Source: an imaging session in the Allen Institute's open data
# Motor cortex that slows its own reward

A mouse was asked to pull a water spout towards its mouth with the activity of forty neurons in its motor cortex. It succeeded on 94 of 96 trials, and it got somewhat faster as it went. Yet the neurons were, on balance, working against it. They grew more active as the spout came near, and the connection to the machine happened to turn that activity into a brake. The signal that moved the spout was strongest after the trial was over, while the mouse drank and most of the cells were quiet. What carried the spout to the mouth was largely noise in the measurement.

Because the circuit gained so little control, the session shows its habits clearly. It responds to an approaching goal step by step, marks the arrival of water, and shuts down during drinking. It kept that routine for sixteen minutes even though the routine delayed the reward.

## Forty cells in two teams

The cells lay 125 µm deep in primary motor cortex, at the top of layer 2/3, in a head-fixed, five-month-old female mouse. They were imaged about 19 times a second. The mouse carried the red calcium indicator jRGECO1a under the Thy1 promoter, which labels cortical pyramidal cells (Dana et al., 2018, PLoS One), so these are presumably excitatory neurons. It had also received a virus aimed at the noradrenaline cells of the locus coeruleus, but nothing here identifies a noradrenaline signal. Percentage changes in activity below are changes in fluorescence.

Each trial began with the spout withdrawing and a sound cue. The mouse then had ten seconds to bring the spout back, in nine steps of about 0.7 mm, after which a lick released water. In the usual version of this task one neuron drives the spout, and mice learn within minutes to raise that neuron's activity more than its neighbours' ("Functional reorganization of motor cortex connectivity during learning", bioRxiv preprint, 2026).

Here all forty cells drove it. Twenty were accelerators, whose fluorescence was added, and twenty were brakes, whose fluorescence was subtracted. Cells alternated between the teams in the order they were listed, and each counted in proportion to its average brightness. When the difference, called the readout here, crossed a threshold, the spout could step. This rule was reconstructed from the recording, and it reproduces the threshold stored by the apparatus almost exactly. A threshold crossing came just before 82% of steps, against 38% of ordinary moments in a trial.

The session opened with eleven complete trials in which the spout moved at random, whatever the cells did. The threshold sat at a level that the readout exceeded 30% of the time in that block. Six complete trials under neural control followed, and then the main block of 96.

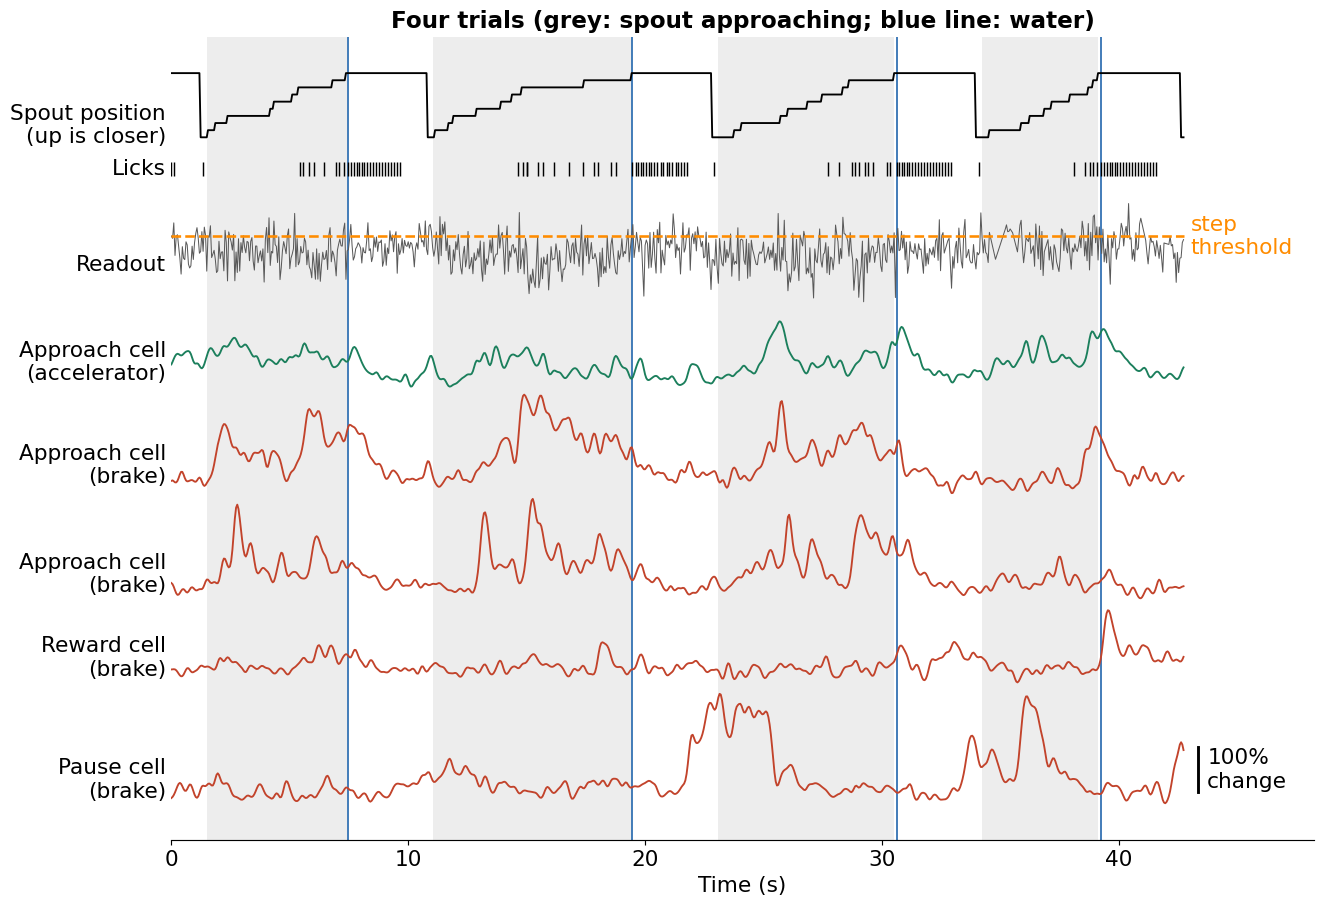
Four consecutive trials show the arrangement. The spout advances in irregular steps, and the tongue starts to touch it after five or six of them. Cells on both teams are active during the approach and subside once water flows. The readout is a ragged band whose tips poke through the threshold.

## What the circuit does

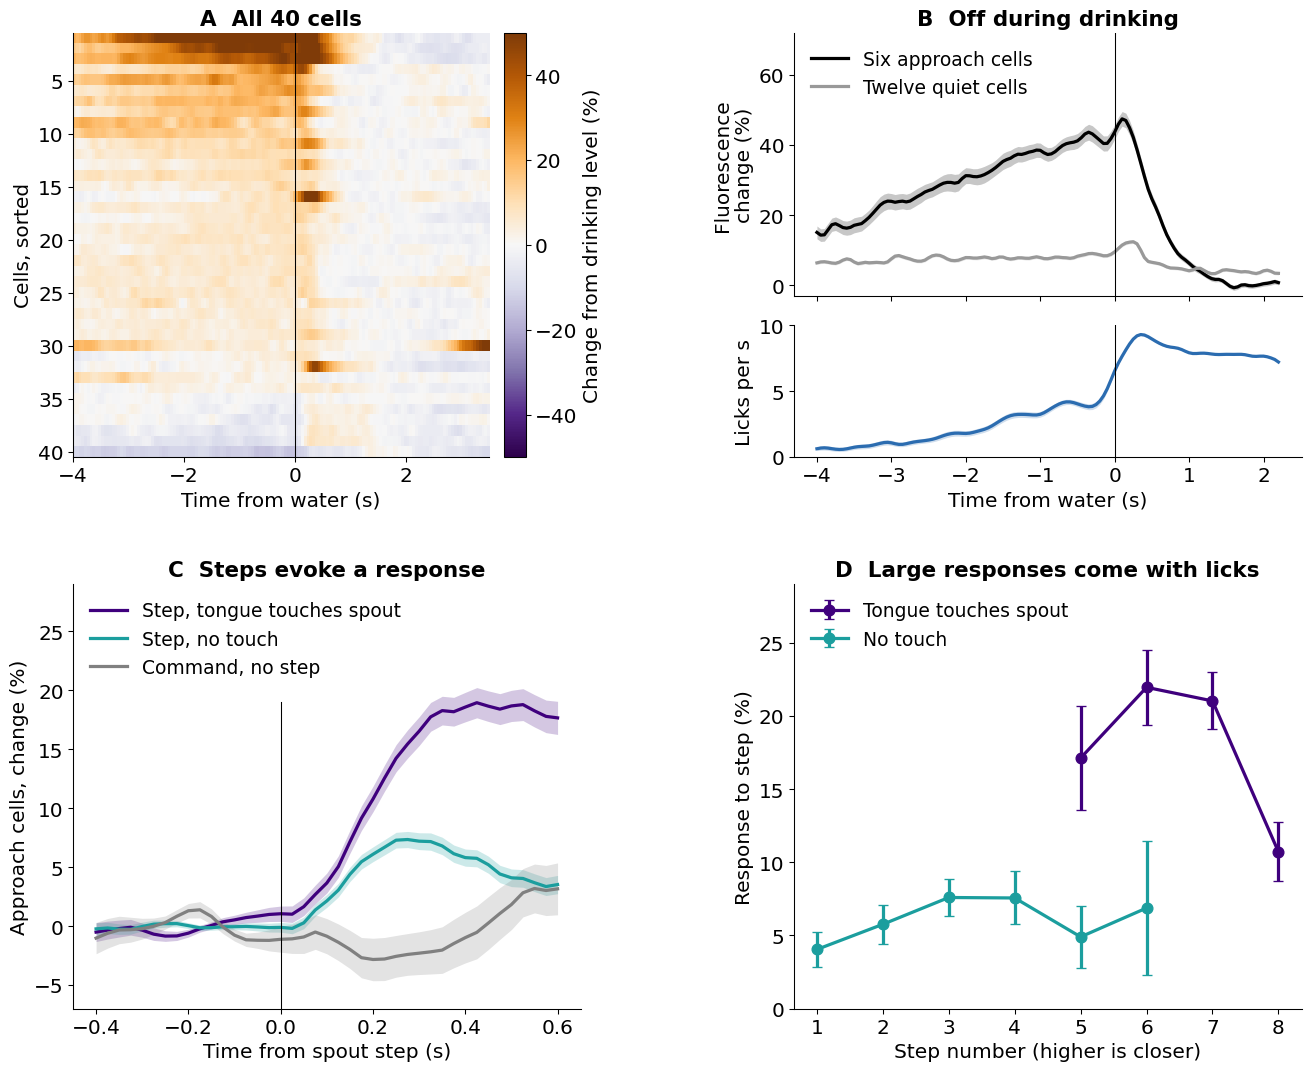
**1. Many cells are active while the mouse seeks water and switch off while it drinks.** Twenty-eight of the forty cells were reliably brighter in the last 1.5 s before water than during drinking, 1 to 2.2 s after it (panel A). Only four showed the reverse. Some of this is a glow shared across the tissue, and between 9 and 18 cells stand out from that background, depending on how it is estimated.

Six cells, called approach cells here, carried the largest changes: 68, 53, 43, 26, 24 and 21%. Together they were more active before water than during drinking on all 94 rewarded trials. They climbed for several seconds, gave a last kick as water arrived, and had fallen halfway back 0.6 s later (panel B).

Their shutdown coincided with the most vigorous licking of the trial. The tongue touched the spout three to four times a second late in the approach and about eight times a second during drinking. These cells therefore do not simply follow the tongue's rhythm. On the two failed trials, when no water came, they were still about 20% above baseline one to two seconds after time ran out. After water they were back near baseline. Two trials are only a hint, but they suggest that getting the water is what ends the activity.

A likely explanation is that the cells take part in aimed, effortful movements towards a target, and drop out when rhythmic drinking, which brainstem circuits are known to generate, takes over. Reaching with the tongue, bracing the forelimbs and mounting arousal would all fit. Without video they cannot be separated.

**2. Steps of the spout excite the approach cells, most strongly when they bring it within reach of the tongue.** Part of the smooth climb is really a staircase. A step raised the six cells by 11% on average, against 4% for randomly chosen moments in the same trials. The response reached half its height in about 0.16 s. It grew from 3% for the first step to about 20% for the sixth and seventh, then fell to 11% for the eighth.

The large responses came with licks (panels C and D). At the fifth and sixth steps, the cells rose by 20% when the tongue touched the spout and by only 5% when it did not. Without a touch, each of the first six steps gave 4 to 8%, with little sign of growth as the spout neared.

In a closed loop it is hard to tell whether cells cause an event or respond to it. Here they respond. On 67 occasions, well apart from any real step, the apparatus issued a command but no step was registered, and the cells did not rise (−2%, against +11% for commands that were carried out). And in the opening block, when the cells had no control at all, they still climbed from the fifth step onwards, although the steps there came too fast to separate their effects.

The mouse evidently senses each step, perhaps by sound or through its whiskers. The cells probably reflect the movement that a step provokes, such as a reach with the tongue, more than the nearness of the goal itself. Licks that fell short went unrecorded, so even the small responses could be motor. Distance, elapsed time and licking each predicted about 40% of the variation in the six cells' average activity.

The routine did not need neural control to appear. Across the forty cells, the pattern of approach activity in the random block closely matched that in the main block (correlation 0.92). The mouse brought it to the session, possibly from earlier training.

## What the machine made of it

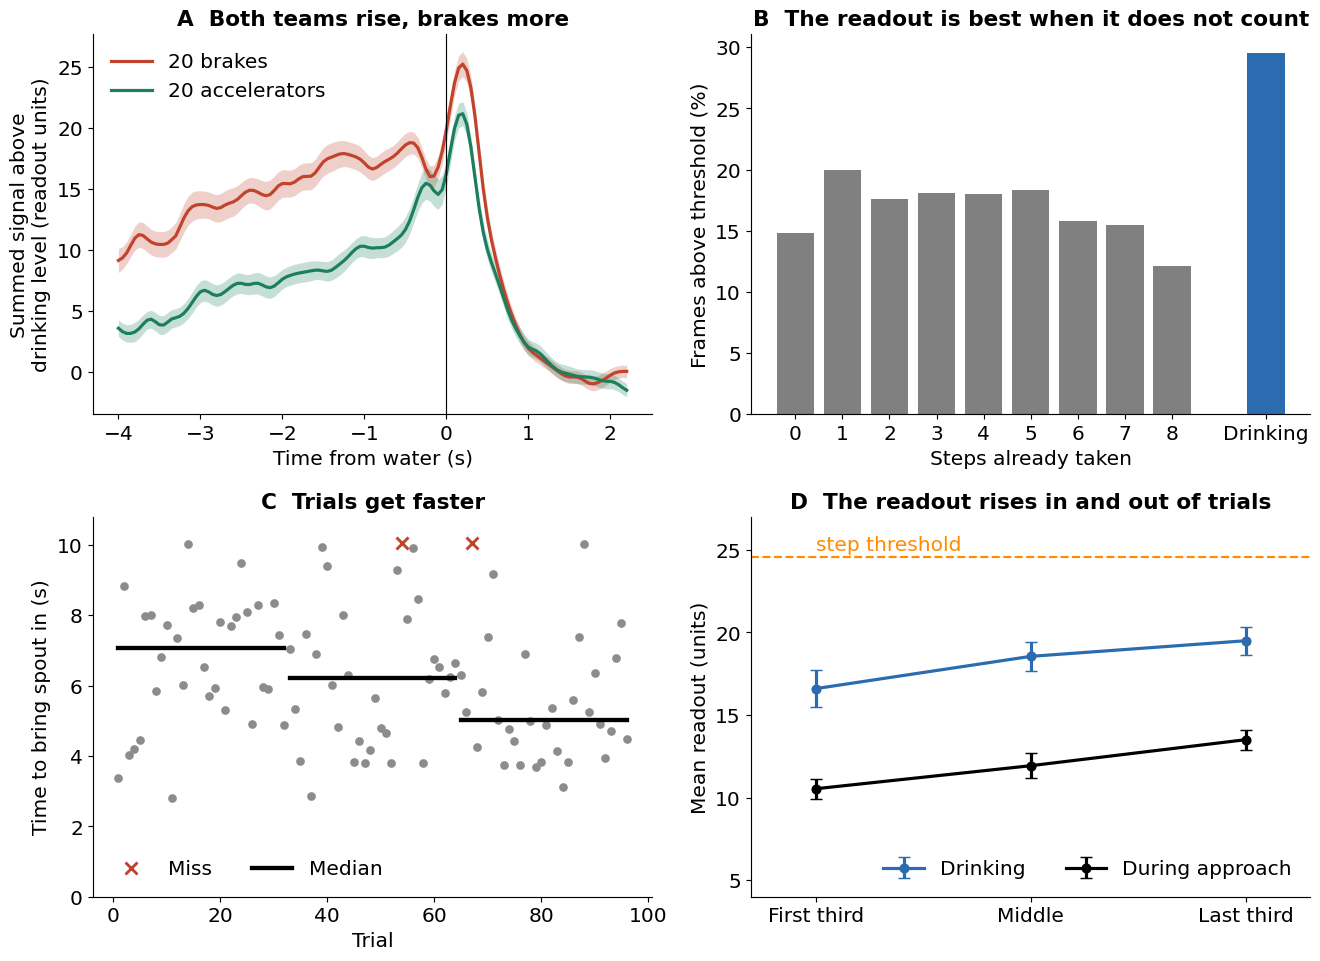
**3. The circuit's own approach activity acts as a brake.** Both teams rose during the approach, so most of their activity cancelled. The readout kept only 17% of the slow variance that a plain sum of the same cells would have had. The remainder pointed the wrong way (panel A). Just before water, the accelerators were adding 11 units to the readout relative to drinking, and the brakes were removing 17. For scale, the readout averaged 11 units during trials and the threshold stood at 24.6.

As a result, the readout was above threshold for 17% of the time during trials and for 30% of the time during drinking, when it could earn nothing (panel B). It was higher during drinking than during the preceding approach on 83 of 94 trials. In a simple simulation of the spout, the activity seen during drinking would have finished a trial in about 3.6 s. The real median was 6.0 s.

The readout did worst with one step to go, clearing threshold 12% of the time. That last step took 0.94 s on average, compared with about 0.65 s for steps in the middle of the run. Here a negative feedback loop probably runs through the animal. Late steps excite the approach cells, the two strongest of them are brakes, and the next step is delayed. The six cells account for all of this final sag. But three of them are accelerators, so together they supply only one of the six units separating approach from drinking. The rest comes from smaller changes in other cells, some probably caused by tissue movement.

The brakes need not be a special kind of cell. Dealing the same forty cells into two random teams gave an imbalance at least this large, in one direction or the other, 44% of the time. With responses so unequal, the luck of the deal decides which team wins.

**4. Noise is enough to earn the water.** Cancelling the shared activity left the readout dominated by what the cells do not share. About 71% of its variance was flicker from one image to the next. This flicker was independent between cells and grew with their brightness, as expected of the random arrival of photons. The average readout stayed well below threshold, and the flicker repeatedly carried it across.

A simulated readout held at the real average level, with this noise and no changing neural activity at all, completed 86 to 98% of trials in a median of 6.3 to 7.5 s, depending on how quickly the spout can step again. The mouse completed 98% in 6.0 s. Its success rate is therefore no evidence of skill. The neurons did matter, since their slow changes moved the readout nearer to or further from threshold, but they were adjusting the rate of a process that would have run without them.

**5. Trials got faster, with no sign that the teams learned their roles.** The median time to bring in the spout fell from 7.1 s in the first third of the block to 6.2 s and then 5.0 s (panel C). The trend was weak against the scatter (rank correlation −0.22), and fast and slow trials came in runs, so it is statistically fragile.

If the circuit had learned to push during trials, the readout should have risen specifically then. It rose by 3.0 units during trials and by 2.9 during drinking (panel D). The part specific to trials was 0.1 units, with an uncertainty of about 3 either way. Twenty-one of the forty cells changed in the direction that helped their team, which is what coin tosses would give.

One cell looked like a learner. The strongest approach cell, a brake, cut its response from 92% in the first third to 57% in the last. But two accelerators among the approach cells also lost about a third of their responses, which hurt performance, and the second strongest brake did not change (49% and 48%). Waning vigour as thirst eased would explain this as well as learning would. The image also slid sideways by about 3 µm, mostly in the second half, enough to change the apparent brightness of individual cells. A learned, sustained shift in activity cannot be excluded.

Other work suggests why learning might be slow. Monkeys adapt within a session when an interface asks for patterns that their motor cortex already produces, but need days of training for patterns outside that repertoire (Sadtler et al., 2014, Nature; Oby et al., 2019, PNAS). This readout lay at 84 degrees to the population's dominant pattern, nearly a right angle, as most random splits would. The session is a weak test of that idea, however. It was short, its feedback was mostly noise, and water came almost every time anyway.

## Cells with other jobs

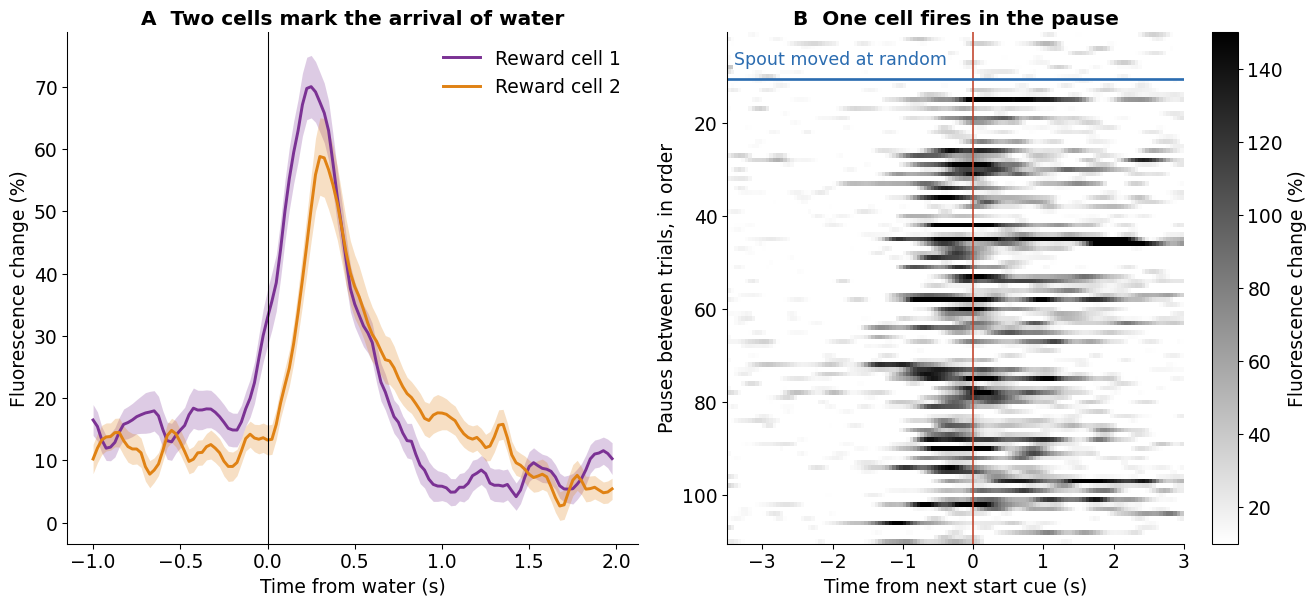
**6. Two cells mark the arrival of water.** As the approach cells were about to shut down, two others gave a brief burst (panel A). One peaked about 0.23 s after the valve opened, 56% above its preceding level, and the other at 0.30 s, 50% above. Each burst stayed above half its height for only about a third of a second, although drinking went on for more than two seconds. Each cell rose on about four trials in five, and neither faded over the block.

Licking a dry spout hardly moved them. Averaged over half a second, they rose by 38% and 31% after water, but by only 5% and 3% after unrewarded licks. The seventh step of the spout gave 7% and 2%.

The two may not carry the same message. The earlier cell began rising about 0.1 s before the valve opened, around the time of the final step. It also responded nearly as well in the opening block (30%), where on nine of eleven trials the valve opened for only a tenth as long. The later cell rose only after the valve opened, and barely responded in that block (2%). One guess is that the first marks the spout's arrival or the lick that collects the reward, and the second marks a real mouthful of water. But the later cell also ignored that block's two full-sized rewards, so reward size may not be the reason.

**7. One cell fires in the pause, before the next trial begins.** A single neuron was quiet through the late approach and the first two seconds of drinking, then burst in the gap between trials (panel B) and sometimes after the cue. It averaged more than 50% above baseline around the next cue in 41 of 95 pauses, and its largest bursts more than doubled its fluorescence. Bursts began a median of 3.1 s after water and 0.7 s before the cue. In 93% of them the cell was already active before the spout withdrew, so neither the cue nor the withdrawal can be the trigger.

The cell burst in none of the ten pauses of the random block, where most rewards were tiny, and in only two of the next fifteen. After that it burst in 40 of 85. It may have been recruited early on, but its bursts showed no trend across the main block (rank correlation 0.01), and they did the mouse no evident good. The cell was a brake, and the size of its burst did not predict the length of the next trial (rank correlation 0.03).

The preprint cited above found that changes in connections during learning are concentrated in cells active before the trial, which makes it tempting to call this cell preparatory. It could instead belong to the late stage of a drink, such as a swallow or the water running out, since it also stayed silent after both failed trials. It does not simply mark the end of licking. In about half of the pauses the tongue was still touching the spout as the next trial began, and the cell burst about as often in those.

**8. Nearly a third of the cells hardly take part.** Twelve cells produced ten or fewer clear calcium transients in sixteen minutes, and one produced none. The busiest produced 166. Single spikes could easily be missed at this noise level, so quiet need not mean silent. Eleven of the twelve still differed reliably between approach and drinking, but the group's average change was only 4%, which surrounding fibres or slight tissue movement could supply.

These cells still had a full vote. The interface weighted cells by brightness, so a neuron that almost never burst contributed its share of noise and little else. Sparse activity is a familiar feature of layer 2/3, and it helps explain why pooling forty cells gave such a poor control signal.

## How far this goes

This is one session in one mouse, with cells picked by hand, so the fractions are not a census of motor cortex. The most serious rival explanation is brain movement. The tissue shifted by about 0.6 µm between approach and drinking, so regularly that crediting the shift with everything it could explain removes half to four-fifths of the approach signal. But at moments when the tissue was in the same position, the approach cells were still 42% above baseline before water and 6% above during drinking. Steps also seem to provoke a jolt: several cells, including all four that looked brighter during drinking, dimmed by 4 to 9% within about 0.2 s. The large signals are very probably neural, while changes below about 10% may not be, and movement in depth was not measured.

The best-supported picture is of a patch of motor cortex that follows the pursuit of water closely and lets go once the water is won. Connecting those cells to the spout did not, in a quarter of an hour, visibly reorganise them around their new effect on the world.

